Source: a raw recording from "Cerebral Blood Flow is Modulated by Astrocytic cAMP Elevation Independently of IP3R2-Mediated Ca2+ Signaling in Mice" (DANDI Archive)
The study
The authors ask whether a rise in astrocyte cAMP changes the diameter of brain vessels, and whether calcium release through the IP3 receptor type 2 (IP3R2) is needed. In test mice, cortical astrocytes express bPAC, an enzyme that makes cAMP under blue light.

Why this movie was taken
It is one of many recordings, from a control mouse in the comparison group for bPAC mice. Female, 12 weeks, awake; somatosensory cortex seen from above by one-photon macroscope. The file's strain field names an Itpr2 (IP3R2 gene) mutant line, but the caption says only control, so the genotype is unsure. Albumin-mScarlet labels blood plasma, so surface vessels are bright. Left: fluorescence. Right: smoothed change from the first 14 s, -5% (black) to +5% (white), mid-grey none. Bright lines along both walls mean widening, dark lines narrowing; one bright and one dark wall means movement. Slow, even brightening of all vessels can be background bleaching. Blue light: 14.2 to 15.2 s; dimming of all vessels then is light leak. 150 frames, 0.6 s apart (3 raw frames averaged), 0 to 89.4 s, an excerpt of a longer recording. Small sideways shifts were corrected and broad brightness changes divided out. Scale not recorded; orientation may be rotated or mirrored.

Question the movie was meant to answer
Without bPAC, do the surface vessels change in width or position around the blue-light pulse, and if so when and where?

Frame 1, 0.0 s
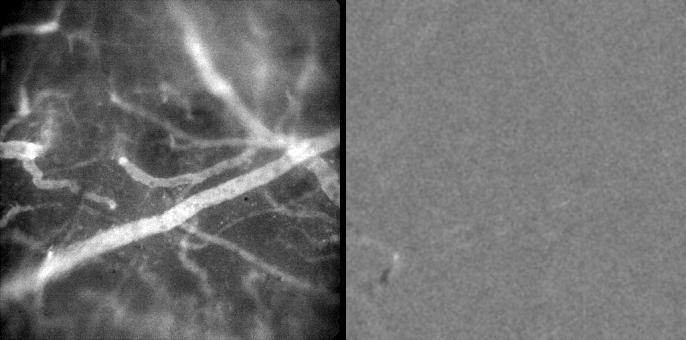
The pial vessels on the surface of somatosensory cortex are carrying blood at close to their baseline calibre, before any blue light. Albumin-mScarlet fills the plasma, so the lumen is visible but not the smooth muscle, pericytes or astrocyte endfeet around it. One wide, even trunk crosses the field. Several vessels converge on one point along it, another wide vessel leaves the opposite side there, and the overlap is the brightest spot in the field, as two stacked plasma columns would be. The trunk is therefore more likely an artery crossing over a vein than a vein collecting tributaries, though flow direction, which would settle this, is not visible. Some narrower vessels end in blunt bright tips, probably where they turn down into the cortex as penetrating arterioles or ascending venules.

In awake cortex, arteriolar smooth muscle sets diameter and fluctuates with neural activity, arousal and movement, while veins mostly follow passively. In test mice, blue light drives bPAC to make astrocyte cAMP. This control asks what the vessels do around the same pulse without that enzyme, including spontaneous or light-related changes.

The change map is almost flat, with no paired lines along vessel walls, so no vessel is clearly wider or narrower than its 14 s average. The exception is a bright-and-dark pair where a small branch meets the trunk near its far end. That pattern suggests a slight local shift, or uneven mixing of plasma and red cells at the junction, rather than dilation.

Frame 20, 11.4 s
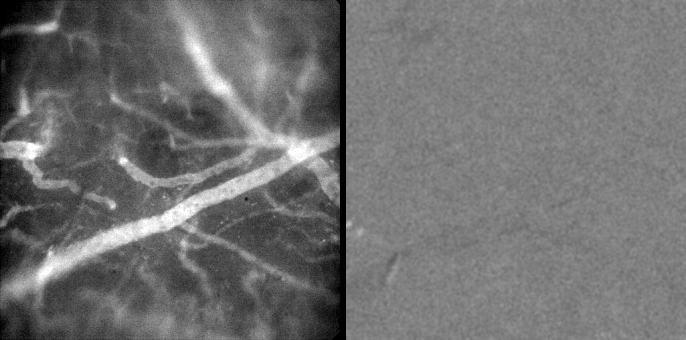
The trunk dilates briefly on its own before any light. Its calibre rises from near baseline at 2.4 s to about 3.6% above it at 3.6 s and is back by 5.4 s, with bright lines along both walls. The branch widens by about 7% and a separate vessel at the field's corner by about 4%, while the wide vessels that converge at the trunk change by about 1% or less. Such selectivity suggests one arterial tree acting together beside unresponsive veins. It does not suit a shift or defocus of the cortex: displacement leaves width unchanged, and the lumen just inside the walls does not dim.

The speed fits relaxing smooth muscle: in awake mice, pial arteries dilated by a mean of 7.5% and peaked 1.3 to 2 s after whisker stimulus onset (PMC7481125). A brief rise in arterial pressure, perhaps with movement, could also stretch the wall. A smaller crest of about 1.4% follows at 7.2 s, then a slight narrowing of about 1.5% at 8.4 to 9.6 s.

At the small branch junction, bright and dark streaks keep swapping while the neighbouring trunk stays in place, favouring shifting plasma and red-cell streams over a local shift. These spontaneous fluctuations set the baseline against which any light response must be judged.

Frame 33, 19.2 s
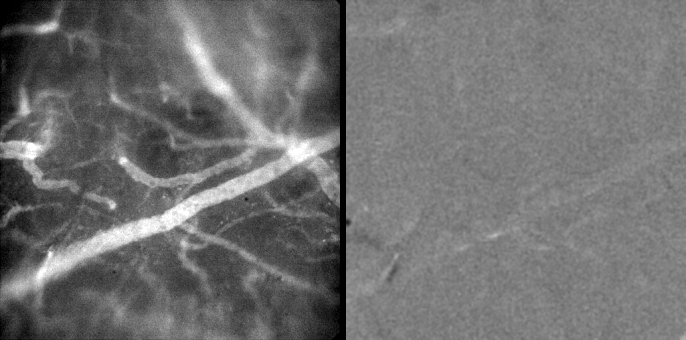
The artery shows no sustained calibre response to the blue pulse. At 14.4 s every vessel dims together, lumen and walls alike; this is the light leaking into the camera, and the trunk's width stays within about half a percent of baseline. A small crest of about 0.8% at 15.0 s is followed by a narrowing of about 1.5% at 16.8 s, with faint dark lines on both walls toward the far end. The trunk stays slightly narrow to 18.0 s, then bright traces at 19.2 s mark a crest of about 0.7%, mostly away from the convergence.

All these values lie within the range seen before the light, about 1.6% below to 3.6% above baseline, and slight narrowing was already present from 12.0 s. Light is therefore probably not their cause, and they look like continuing spontaneous changes in arterial tone or pressure. A light effect as small as these fluctuations cannot be excluded.

At the small branch junction, the bright-dark pair holds one orientation from 16.8 s, and the adjoining vessel dims at 12.6 to 13.8 s and again after the pulse. This steadiness weakens my swapping-streams reading; a small displacement or a sustained shift in plasma and red-cell flow both fit.

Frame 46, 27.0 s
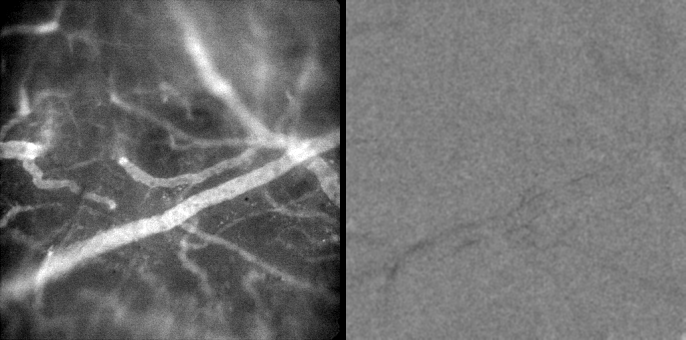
The artery holds no lasting calibre change in the 12 s after the blue pulse but keeps cycling gently. The slight widening of 19.2 s is fading by 20.4 s, when the lumen itself looks a little brighter, and at 21.6 s the trunk measures about 1.6% narrower than baseline along its whole length. The dark line then is clearer on the wall opposite the branch, but an unequal pair does not make this a pure sideways shift, because displacement alone would not change the width. The trunk returns to about 0.5% above baseline at 25.2 s, when the branches below brighten, and narrows again by about 1.8% at 27.0 s, with thin dark lines on parts of both walls.

These changes are no larger than before the light and show no progressive rise or fall, so a response beginning at 19.2 s now looks unlikely. Spontaneous arterial tone remains the simplest explanation, with small pressure changes as the alternative.

At the small branch junction, the bright-dark pair fades at 21.6 s, returns, and is mostly dark at 27.0 s. The adjoining vessel dims when the trunk is wider (19.2 to 20.4 s and 25.2 to 25.8 s) and largely recovers between, as if slightly displaced or compressed by the artery, although a flow change could also do this.

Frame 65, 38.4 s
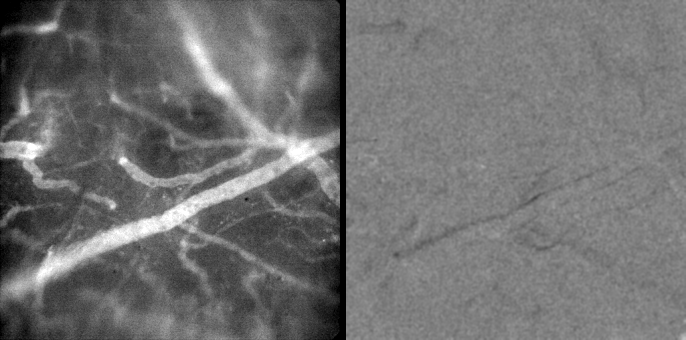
The artery's swings grow in this interval, ending in its clearest narrowing so far. After small movements around baseline to 32.4 s, the trunk narrows by about 2% at 33.6 s. It then widens by about 1.8% at 35.4 to 36.0 s, with bright traces along parts of both walls and along the branches, before tightening again. By 38.4 s its calibre is about 2.5% below baseline in every stretch measured; the branch and the corner vessel narrow by nearly 4%.

The dark line at 38.4 s is strongest on the wall opposite the branch, so the trunk may also have shifted by a fraction of its wall thickness, but a shift alone would not reduce its width. The probable veins also measure 1.3 to 1.8% narrower, so part of this dip may be shared by the whole field, as a pressure or focus change would be. The larger change in the arterial tree still favours a brief rise in arterial tone. Coming 23 s after the light and similar in kind to earlier swings, it offers little evidence of a light response.

The small branch junction darkens from 31.2 to 36.6 s and largely clears by 38.4 s, through both the widening and narrowing of the trunk. A local flow change or displacement therefore fits better than movement shared with the trunk.

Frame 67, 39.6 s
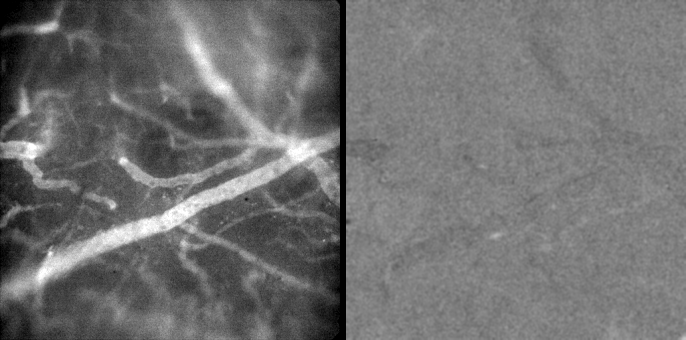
The artery regains near-baseline calibre within about 1.2 s, so the narrowing at 38.4 s was a brief excursion. The trunk is still about 1.6% narrow at 39.0 s and within 0.5% of baseline by 39.6 s. The dark line opposite the branch weakens to a short trace toward the convergence, and the darkening of the branch below has also faded. A tightened arterial wall that relaxes again could produce this, as could a short-lived pressure change; a stable constriction could not.

At 39.6 s, faint diffuse dimming lies within parts of the trunk, the large tributary and the wide vessel at the field's edge, without paired wall lines. The blood columns look slightly dimmer, not thinner, probably from a small change in cortical depth or tilt; shifting red-cell content is less likely across separate vessels. A small bright patch has appeared on the trunk's branch-side wall, on the far-end side of the branch. It has no partner on the opposite wall and cannot be interpreted as dilation of the whole vessel.

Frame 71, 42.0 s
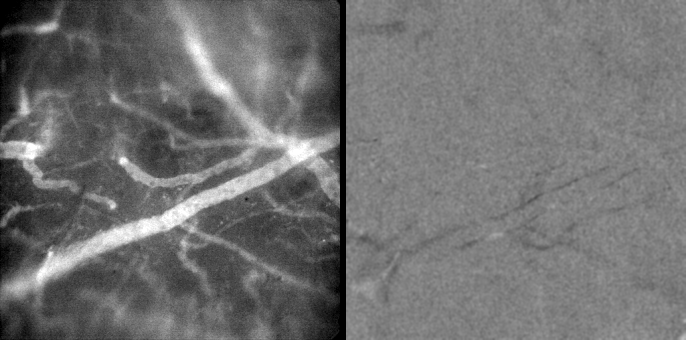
The artery makes a full swing in under 2 s, from slightly wide to narrow. The trunk is about 1.1% above baseline at 40.2 s, when the branches below brighten, and about 2.1% below it at 42.0 s. By then dark lines follow much of the wall opposite the branch and parts of the branch-side wall, and the branches and corner vessel darken too. Because all measured stretches narrow together, by 1.7 to 2.4%, this is a real fall in apparent calibre rather than a sideways shift.

Narrowing shared by the trunk, its branches and the corner vessel suits a brief rise in smooth muscle tone across the arterial tree, or a drop in arterial pressure. Arising 26 s after the light and repeating the excursion at 38.4 s, it is probably spontaneous.

The small branch junction darkens from 40.2 s, before the trunk, and shows a bright-dark pair at 42.0 s, so the two are not synchronous.

The bright patch on the trunk's branch-side wall persists and is strongest at 40.2 to 40.8 s. A change in plasma stream or edge position there is possible, but there is no matching change on the opposite wall.

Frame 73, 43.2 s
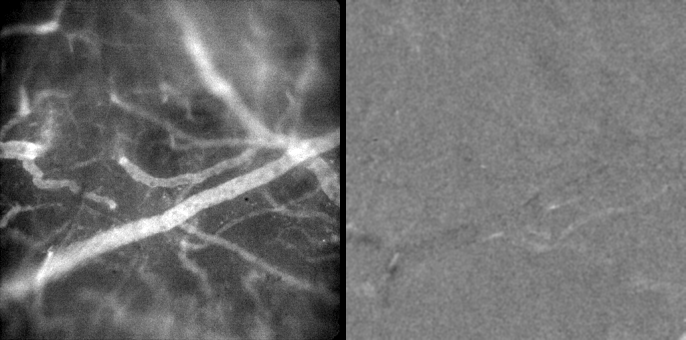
The artery's narrowing lasts about a second and then releases within a single 0.6 s step. At 42.6 s the trunk is still about 2.4% below baseline, with dark lines along much of the wall opposite the branch and part of the branch-side wall, and the branch measures more than 4% narrow. By 43.2 s the trunk is within half a percent of baseline. A short dark stretch remains on one wall, with small bright patches on the other, so the vessel may also have moved very slightly.

The thin branches flip from dark to bright along their length. They are too narrow to show clearly separate walls, but they change in the same direction as the trunk and in almost the same frames, as connected parts of one arterial tree would. Rapid relaxation of smooth muscle or a rebound in arterial pressure could both drive this; sharper focus in the branches alone would not explain the trunk's change in width.

The small branch junction, mostly dark at 42.6 s, shows its bright-dark pair again at 43.2 s. At 28 s after the light, these changes look spontaneous.

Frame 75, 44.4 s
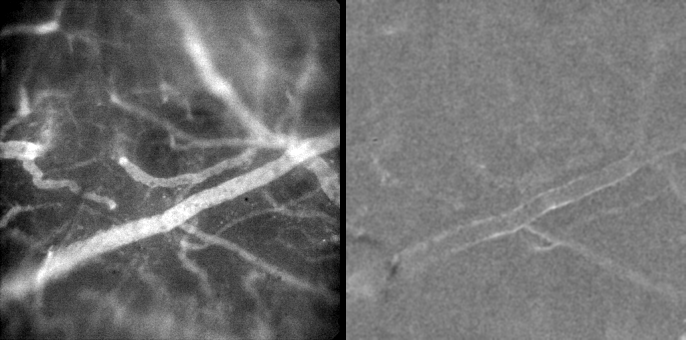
The artery dilates rapidly, its clearest calibre change so far. From about 2.4% narrow at 42.6 s, the trunk reaches about 5% above baseline at 43.8 s and holds about 4.6% at 44.4 s, with bright lines along most of both walls on each side of the convergence. The branch widens by about 8% and the corner vessel by over 4% at 43.8 s, and the thin curved branch brightens with them.

The wide vessels that converge beneath the trunk do not take part: their calibre stays within about 0.3% of baseline at 43.8 s, although a 5% change would be plain. That selectivity argues against a whole-field change in depth, tilt or focus and against a rise in venous pressure, and supports the trunk being an artery. Swift relaxation of smooth muscle fits, since awake pial arteries can dilate by several percent within 1.3 to 2 s of a brief stimulus (PMC7481125). A surge in arterial pressure could add passive stretch. Neither wall tone nor pressure is reported here.

The small branch junction keeps its bright-dark pair, with the adjoining vessel darkest at 43.8 s, again when the artery is widest. Starting nearly 29 s after the light and resembling the smaller event at 3.6 s, the dilation is probably spontaneous.

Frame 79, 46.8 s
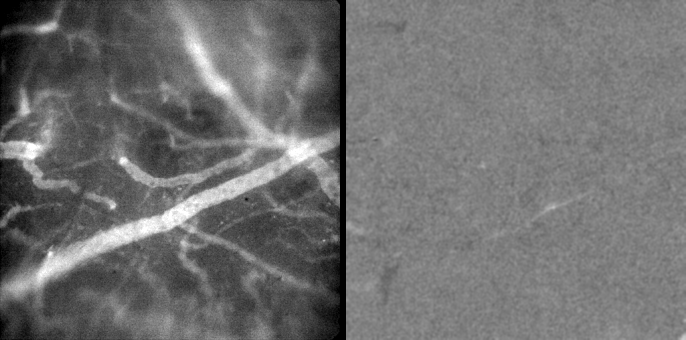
The artery's dilation subsides almost as quickly as it came. The trunk is about 2.2% wide at 45.0 s and about 1% wide by 45.6 s; the line opposite the branch has almost gone and the branches have nearly lost their brightening. The whole event, from crossing baseline to within 1% of it, lasts about 2 to 2.5 s. That is short for a sustained hyperaemic response but suits a small spontaneous swing in arterial tone, or a brief arterial pressure pulse. It shows no plateau of the kind a lasting vasodilator signal would be expected to give.

One short stretch of the branch-side wall, between the branch and the convergence, stays bright through 46.8 s with no partner on the opposite wall. It lies on the other side of the branch from the patch seen at 39.6 to 42.0 s, so these are two separate spots. A plasma-rich stream along that wall, or a small shift of that edge, could cause it; it does not show widening of the whole vessel.

The small branch junction's bright-dark pair also fades, leaving a weak dark smear. No new light-linked response appears.

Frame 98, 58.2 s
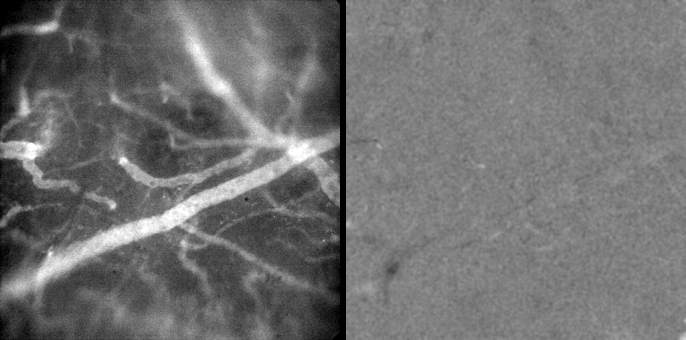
The artery goes on swinging around baseline, with two small widenings before another narrowing. At 47.4 to 48.0 s faint bright lines return along both walls, about 1.5% above baseline, and at 51.0 to 51.6 s the trunk is again about 1.3% wide as the branches brighten. At 52.8 s it is about 1.7% narrow, with a dark line along much of the wall opposite the branch and dimmed branches, the pattern of 42.0 s. The branches recover by 54.0 s, while the trunk stays about 1% narrow for several seconds, chiefly toward its far end. The repeated swings fit fluctuating arterial tone or pressure. More than 30 s after the light, they look spontaneous.

The bright stretch between the branch and the convergence weakens after 48.6 s, and by 50.4 s the earlier spot on the other side of the branch is visible again. Their alternation favours changing plasma streams near the branch mouth over a lasting shift of either edge.

The small branch junction and adjoining vessel darken at 49.8 to 51.6 s and again from 55.8 s, when the trunk is little changed, so a local cause remains plausible there. A short vessel at the field's edge keeps a thin dark line on one side, without a partner to indicate narrowing.

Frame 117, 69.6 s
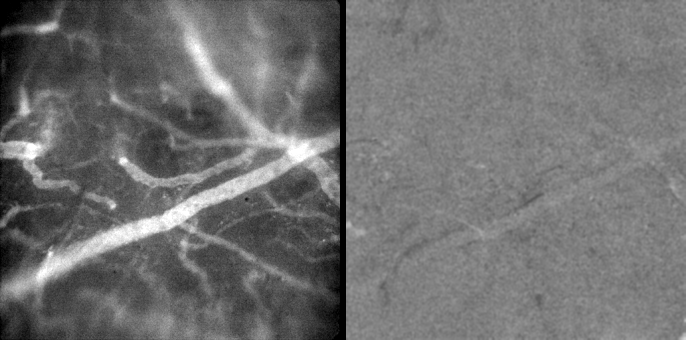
The artery keeps fluctuating without a sustained change. It is about 1.4% narrow at 61.2 s, briefly a little wide at 63.0 s, and about 2.4% narrow at 64.2 to 64.8 s, when dark lines follow much of the wall opposite the branch. It then widens to about 1.9% above baseline at 66.6 s, with bright traces along the branch-side wall and the branches and fainter ones toward the convergence. The far stretch, middle and convergence all widen together, so this is a change in calibre although one wall shows it more. By 69.6 s the trunk is about 2% narrow again.

This narrow-then-wide sequence repeats the one at 42.6 to 43.8 s in smaller form, as spontaneous constriction and relaxation of the arterial wall might. Passive responses to arterial pressure remain possible.

At 69.6 s the lumen is slightly brighter and a thin side vessel meeting the opposite wall brightens. Sharper focus or a plasma-rich stretch in the side vessel could contribute.

The small branch junction, dark through 67.8 s, largely clears at 69.6 s as the trunk narrows, as it did at 38.4 s. It stayed dark through the swings between, so this may be coincidence. More than 54 s after the light, these changes look spontaneous.

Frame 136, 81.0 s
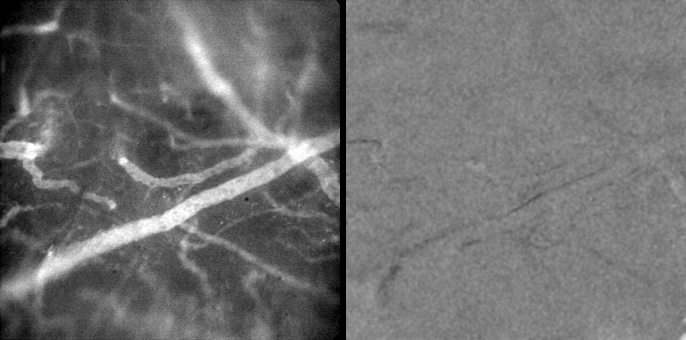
The artery spends most of this interval slightly narrow. It deepens to about 3% below baseline at 73.2 s, the narrowest so far, with dark lines along much of the wall opposite the branch, a partner on part of the branch-side wall, and dimmed branches. It relaxes to about 0.5% above baseline at 76.2 s, then narrows again to about 2.2% at 79.2 s and 2.4% at 81.0 s. All stretches of the trunk take part, so the patchy partner line does not mean movement alone.

Repeated constriction fits a modest rise in arterial tone. Yet several probable veins have also measured about 1% narrow since about 50 s, so part of the longer trend may be a slow drift in focus or contrast shared by the whole field. No persistent calibre change can be claimed from it.

The side vessel's brightening at 69.6 s is gone by 71.4 s.

The small branch junction darkens again from 70.8 s and stays dark at 75.6 s, when the trunk has relaxed, and at 73.2 and 79.2 s, when it is narrow. This favours a local cause, such as altered plasma flow or a local displacement. Nearly a minute or more after the light, these changes look spontaneous.

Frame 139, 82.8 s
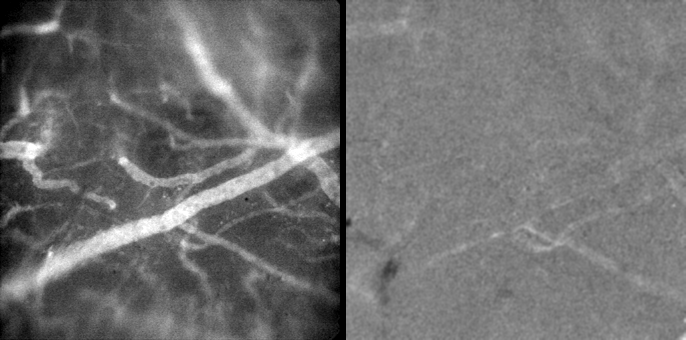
The artery switches from narrow to wide within about 1.2 s. The trunk is about 2.6% below baseline at 81.6 s, with a clear dark line opposite the branch, and about 1.6% above it at 82.8 s, when a bright line follows the branch-side wall. The branch widens by nearly 6% and the corner vessel by nearly 4%, and the thin curved neighbour brightens along its length. The brightening begins in the branches at 82.2 s, while the trunk is still slightly narrow.

This repeats the reversal of 42.6 to 43.8 s in the same set of vessels. The wall opposite the branch brightens little because it started from a deeper dip, but it moves outward too, and the trunk's width increases in all stretches. The probable veins do not widen. A relaxation of arterial smooth muscle therefore fits better than movement of the awake cortex, with a surge in arterial pressure as the alternative.

The small branch junction darkens strongly at 82.2 to 82.8 s. It was already dark before this swing, and its changes have not followed the trunk consistently, so a local cause remains likely.

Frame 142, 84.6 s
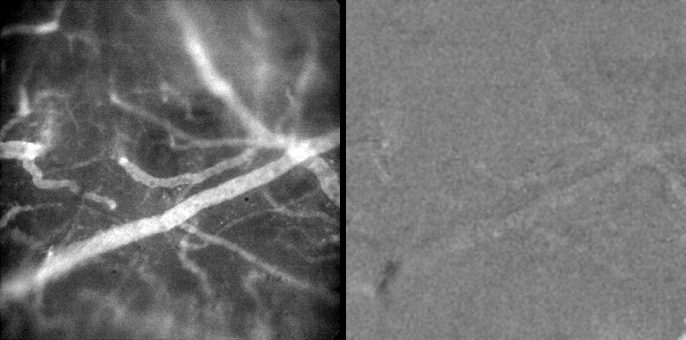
The artery's dilation crests at 83.4 s and is over by 84.6 s, so this swing also leaves no lasting change in calibre. The trunk is about 2.0% wide at 83.4 s, 1.0% at 84.0 s and back at baseline at 84.6 s. The branches fade over the same 1.2 to 1.8 s: both are still bright at 83.4 s, fainter at 84.0 s and almost gone by 84.6 s. A wall regaining its tone would narrow trunk and branches together in this way; a falling arterial pressure would do the same.

At 84.6 s the trunk's lumen is slightly brighter toward the convergence, beside a faint dark wall opposite the branch. With the overall width near baseline, this resembles the 69.6 s pattern and suggests slightly sharper focus or a small shift rather than narrowing.

The small branch junction stays dark throughout, only somewhat weaker, while the trunk and branches recover. This again favours a partly local cause there.

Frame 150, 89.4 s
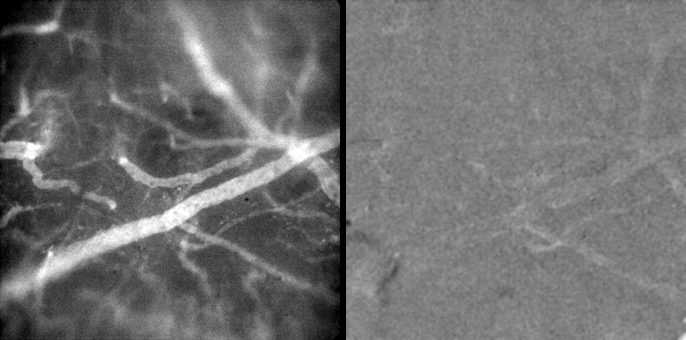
The artery repeats its narrow-then-wide swing, and the excerpt ends while it is still widening. The trunk is already about 2.3% narrow at 85.2 s and stays about 2 to 2.6% narrow through 88.2 s. The dark line is clearer opposite the branch, with patchy partners on the branch side, but all stretches are narrowed, so this is more than an edge shift. By 88.8 s it has nearly recovered and the thin curved branch brightens; by 89.4 s the trunk is about 1% wide, the straighter branch is clearest, and faint bright traces lie on parts of both walls.

A constriction held for about 3 s and then released suits spontaneous changes in arterial tone, although arterial pressure could contribute. A slight drop in width shared by the probable veins late in the movie means that part of the dip may be slow drift.

The small branch junction stays dark, regaining a faint bright-dark pair at 89.4 s, so its cause remains unsettled.

Over the 74 s after the light, this control shows no clear, sustained calibre change linked to the pulse. Its probable artery dilates and constricts briefly by a few percent, as it did before the pulse.

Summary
Cortical surface vessels change calibre in two main ways: arteriolar smooth muscle changes tone, while veins mostly follow pressure passively. Albumin-mScarlet shows the plasma column, not the wall cells. The wide trunk, probably an artery crossing over a vein, fluctuated around baseline throughout, with crests about every 4 to 5 s. It widened by about 3.6% at 3.6 s, before the light. Its largest dilation, about 5%, came at 43.8 to 44.4 s, directly after a 2.4% narrowing, and was nearly over by 45.6 s. Smaller crests followed at 66.6 and 83.4 s (about 2%). Narrowings of about 2 to 3% came at 38.4, 42.6, 64.8, 73.2, 81.6 and 85.8 s. Branches and a separate corner vessel swung with the trunk, whereas the wide converging vessels, probably veins, did not share its dilations. That selectivity and the fall or rise in width along the whole trunk favour spontaneous changes in arterial tone over movement of the cortex. Arterial pressure could contribute; neither was measured.

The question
The movie answers partly. Without bPAC, no surface vessel shows a clear, sustained change in width or position after the light. At 14.4 s all vessels dim together from light leak, without a change in calibre. From 15.0 to 24 s the trunk stays between about 1.6% narrow and 0.8% wide, within its range before the pulse. The 43.8 s dilation comes 29 s after the light, and a similar one precedes the pulse, so it is probably spontaneous. In another recording of this mouse, a similar trunk dilated by about 10% some 50 s after the light and recovered within several seconds. In a bPAC mouse from the same set, by contrast, three surface vessels averaged about 5 to 13% wider from 20 to 75 s. A slow narrowing of 1 to 2% here is shared by probable veins and may be optical drift. With only 14 s of baseline, one recording cannot exclude a small or delayed light effect.

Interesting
1. Several narrowings were followed directly by dilations (42.6 to 43.8 s; 64.8 to 66.6 s; 81.6 to 83.4 s), with trunk and branches changing in nearly the same frames. Tone intrinsic to the vessel could contribute: in awake mice, spontaneous arteriole fluctuations persisted when local neural activity was suppressed (PMC7556878). Brief arousal or movement is another possibility. Confidence is moderate that calibre changed and low on cause. Body video, arterial pressure recording and smooth muscle calcium imaging would test it.

2. The small branch junction near the trunk's far end changed often, did not follow the trunk's width, and was darker late in the movie. Altered mixing of plasma and red cells or a local displacement could explain it. Confidence is high that it changed, low on cause. Fast two-photon imaging of labelled red cells and vessel wall would separate these.

3. Two separate spots on the branch-side wall, one on each side of the branch, brightened without a partner on the opposite wall: one at 39.6 to 42.0 s and again from 50.4 s, the other most clearly at 45.0 to 48.6 s. They could be shifting plasma streams near the branch mouth. Confidence is low; line scans across the lumen with labelled red cells would test it.

